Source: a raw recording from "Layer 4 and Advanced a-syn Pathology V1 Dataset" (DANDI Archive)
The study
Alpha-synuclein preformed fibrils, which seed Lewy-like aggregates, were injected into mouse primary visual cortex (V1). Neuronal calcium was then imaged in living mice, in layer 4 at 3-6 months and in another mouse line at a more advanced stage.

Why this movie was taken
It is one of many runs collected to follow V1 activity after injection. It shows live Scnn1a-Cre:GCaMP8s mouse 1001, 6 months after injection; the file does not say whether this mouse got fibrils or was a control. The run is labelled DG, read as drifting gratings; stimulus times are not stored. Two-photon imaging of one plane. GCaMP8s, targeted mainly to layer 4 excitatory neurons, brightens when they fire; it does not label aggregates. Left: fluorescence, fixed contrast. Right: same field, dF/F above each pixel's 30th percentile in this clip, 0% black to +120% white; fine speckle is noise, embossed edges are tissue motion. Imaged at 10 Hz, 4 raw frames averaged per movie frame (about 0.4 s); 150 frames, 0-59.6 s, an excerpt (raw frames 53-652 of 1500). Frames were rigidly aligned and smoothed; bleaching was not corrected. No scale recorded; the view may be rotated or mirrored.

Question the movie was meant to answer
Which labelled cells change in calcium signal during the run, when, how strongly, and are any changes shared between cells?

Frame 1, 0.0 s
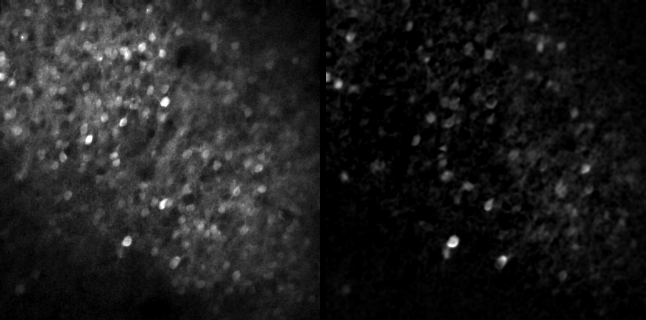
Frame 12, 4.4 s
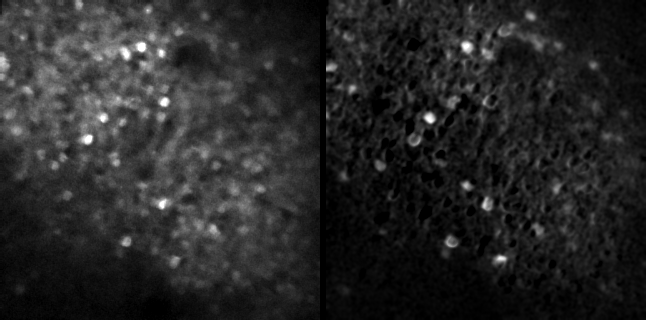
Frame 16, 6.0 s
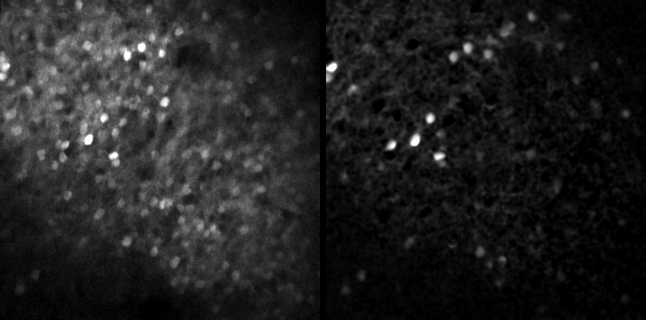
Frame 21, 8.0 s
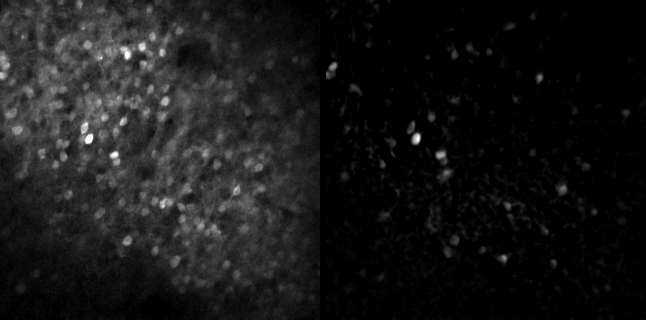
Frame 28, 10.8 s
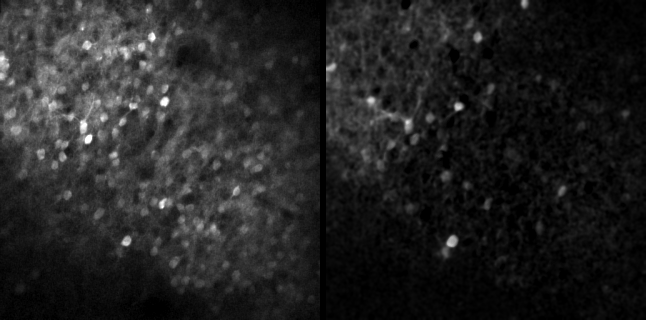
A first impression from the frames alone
A triangular profile comes and goes opposite to the pair beneath it and may report depth. A small triangular signal is visible at 0-3.2 s, absent at 4.8-8.4 s while the pair is bright, visible again in many frames from 11.6 to 27.2 s while the pair is often a hole, not evident in the sampled frames from 30 to 56 s while the pair is active, and visible once more at 57.6-59.6 s as the pair fades. It changes near both movements. One reading is a process or neuron in a slightly different plane, which would make it an internal depth marker and weaken several responses the notes call calcium. The other is a real neuron active when the pair is silent, perhaps through local inhibition. Its coexistence with the pair at 57.6-58.0 s shows that the two are not strictly exclusive.

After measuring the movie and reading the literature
A separate nerve-cell branch beside two active cells
A small triangle of light above two touching brain cells is a real branch-like structure, probably part of a different nerve cell with its own activity; it does not truly alternate with the pair, and slow changes in focus cannot be ruled out as part of its brightness.

The cause cannot be settled here: there is no z stack, second colour or stimulus log, and the same patch was found in 0 of 2 other movies of this mouse. What follows concerns one profile in one 60 s excerpt.

What is seen. The triangle is a tapering process whose base lies against the upper of two touching cells. Its signal averages 187 at the start, 185 at 12-28.8 s, 39 at 34-56 s and 117 at the end, while the upper cell goes broadly the other way (r=-0.77). The lower cell is less opposed (r=-0.40).

What was wrong. The process is not absent at 4.8-8.4 s: it stands 150 units above its flanks at 5.6-8.0 s, and the right panel merges it with the bright cell. It does not alternate with the pair either. Of 11 fast steps, 5 are opposite to the upper cell and 6 in the same direction, and two distant profiles are about as opposed. Local inhibition has no support.

Depth or calcium? It dips at both movements, so motion matters. Slow landmark change runs parallel to the triangle; eight landmark components fit about 80% of it in sample and leave no opposition to the upper cell. That counts against a purely neural reading of the slow change. But 5 of 6 held-out landmark fits do no better than time-shifted controls, while one does. Seven of 11 fast steps, including the largest rise at 25.2 s, come without unusual landmark change. The landmarks also differ more between 0-4 and 12-28.8 s, where the triangle is unchanged, than across 30 s, where it falls fivefold. A single depth scale therefore does not account for it, but a mixture of slow focus change and calcium could.

Factorisation gives the process its own component in the whole clip and in odd and even frames, but not within either epoch alone. That it belongs to a third neuron is therefore an inference, about 55%; the parent cell was not found. The upper cell's own trunk is less likely, since trunk and soma are tightly coupled in V1 layer 5 (PMC6974354), another cell type.

Processing. Percentile baseline, smoothing and clipping exaggerate the on/off look. Averaging four frames hides onset times, a single plane cannot separate depth from brightness, and the 600 of 1500 raw frames contain one main switch. None of these creates the profile, which is in the left panel.

The nearest known work, PMC5823956, already describes mixing of neurites and somata; PMC7318612 describes z sensitivity of small structures. Only this instance is new. Nothing links it to alpha-synuclein. It should be neither used as a depth gauge nor pooled with the upper cell.

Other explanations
1. Slow focus change as main cause (about 32%). For: dips at 2 of 2 movements, the creep and in-sample fit above, and one held-out landmark fit that beats all circular shifts (2 field-wide components, R2 0.42, shift maximum 0.36). Against: the other 5 of 6 held-out fits do not beat shifts (R2 0.06-0.23, P 0.18-0.25), and none of the 3 local ones does. An earlier fit (R2 0.39) is matched by 29% of 103 profiles. Landmark difference 0-4 versus 12-28.8 s (0.0217) exceeds that across 30 s (0.0145; within-epoch 0.008-0.009; movements 0.022-0.026), yet the triangle is equal across the larger and falls about fivefold across the smaller. The 8-component fit predicts 170-176 at 24.4 s and 195-201 at 26 s; observed 100 and 249. Landmark texture may itself contain out-of-focus calcium, so it is an imperfect depth measure.
2. Trunk of the upper cell (about 8%). The base touches it and its right side co-varies with the triangle (hp r 0.41, left 0.05; halo could do this). Against: opposite slow levels; V1 layer 5 trunk and soma are highly correlated (PMC6974354, a check, another cell type).
3. Local inhibition (about 2%). Only 5 of 11 steps are opposite, and 2 distant blobs are as opposed (r -0.75, -0.73). Circular shifts gave 0 of 131 at or below -0.77, weak because one step dominates.
4. Display effect: explains the on/off look and the missed 5.6-8 s signal, not the profile.

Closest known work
Nearest: PMC5823956 (FISSA; opened). States that two-photon ROI signals are usually contaminated by surrounding neurites and sometimes nearby somata because of the axial point spread, and separates them with NMF. Same: a process beside a soma, separable by NMF on the whole clip. Differs: method paper, layer 2/3 test data, no such case in the passages read. Left as new: only this one instance.
PMC7318612 (opened): z-shifts of several microns change small structures more than somata; correction uses a reference volume and activity-independent marker. Differs: VIP synaptic boutons; no such reference here.
PMC6974354 (opened): V1 layer 5 trunk and soma signals highly correlated; overlapping dendrites and movement named as contaminants. Differs: sparse layer 5 labelling with tdTomato.
PMC8643497 (opened): fibril-seeded alpha-synuclein and raised S1 activity; passages read do not address this.
PMC6664352 (opened): compartment calcium review; background only.

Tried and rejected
First NMF script failed on a library argument and was rerun. A PCA component of loosely masked texture had r -0.81 with the triangle, but its map is full of active cells and halos, so it was replaced by a stricter mask. Sharpness drops at 4.4 s and about 30 s and recovers within seconds, while the triangle stays low after the second. Landmark fits with 2, 5 and 8 components, field-wide and local, gave mixed results, all listed. NMF by epoch failed to isolate the process. Neighbouring blobs: 0 of 67, 0 of 53 and 0 of 107 pairs in three movies reach r -0.70, but the detector misses the triangle itself, so this says nothing about rarity. Neuropil: high-pass r with the triangle only -0.04 to 0.18.

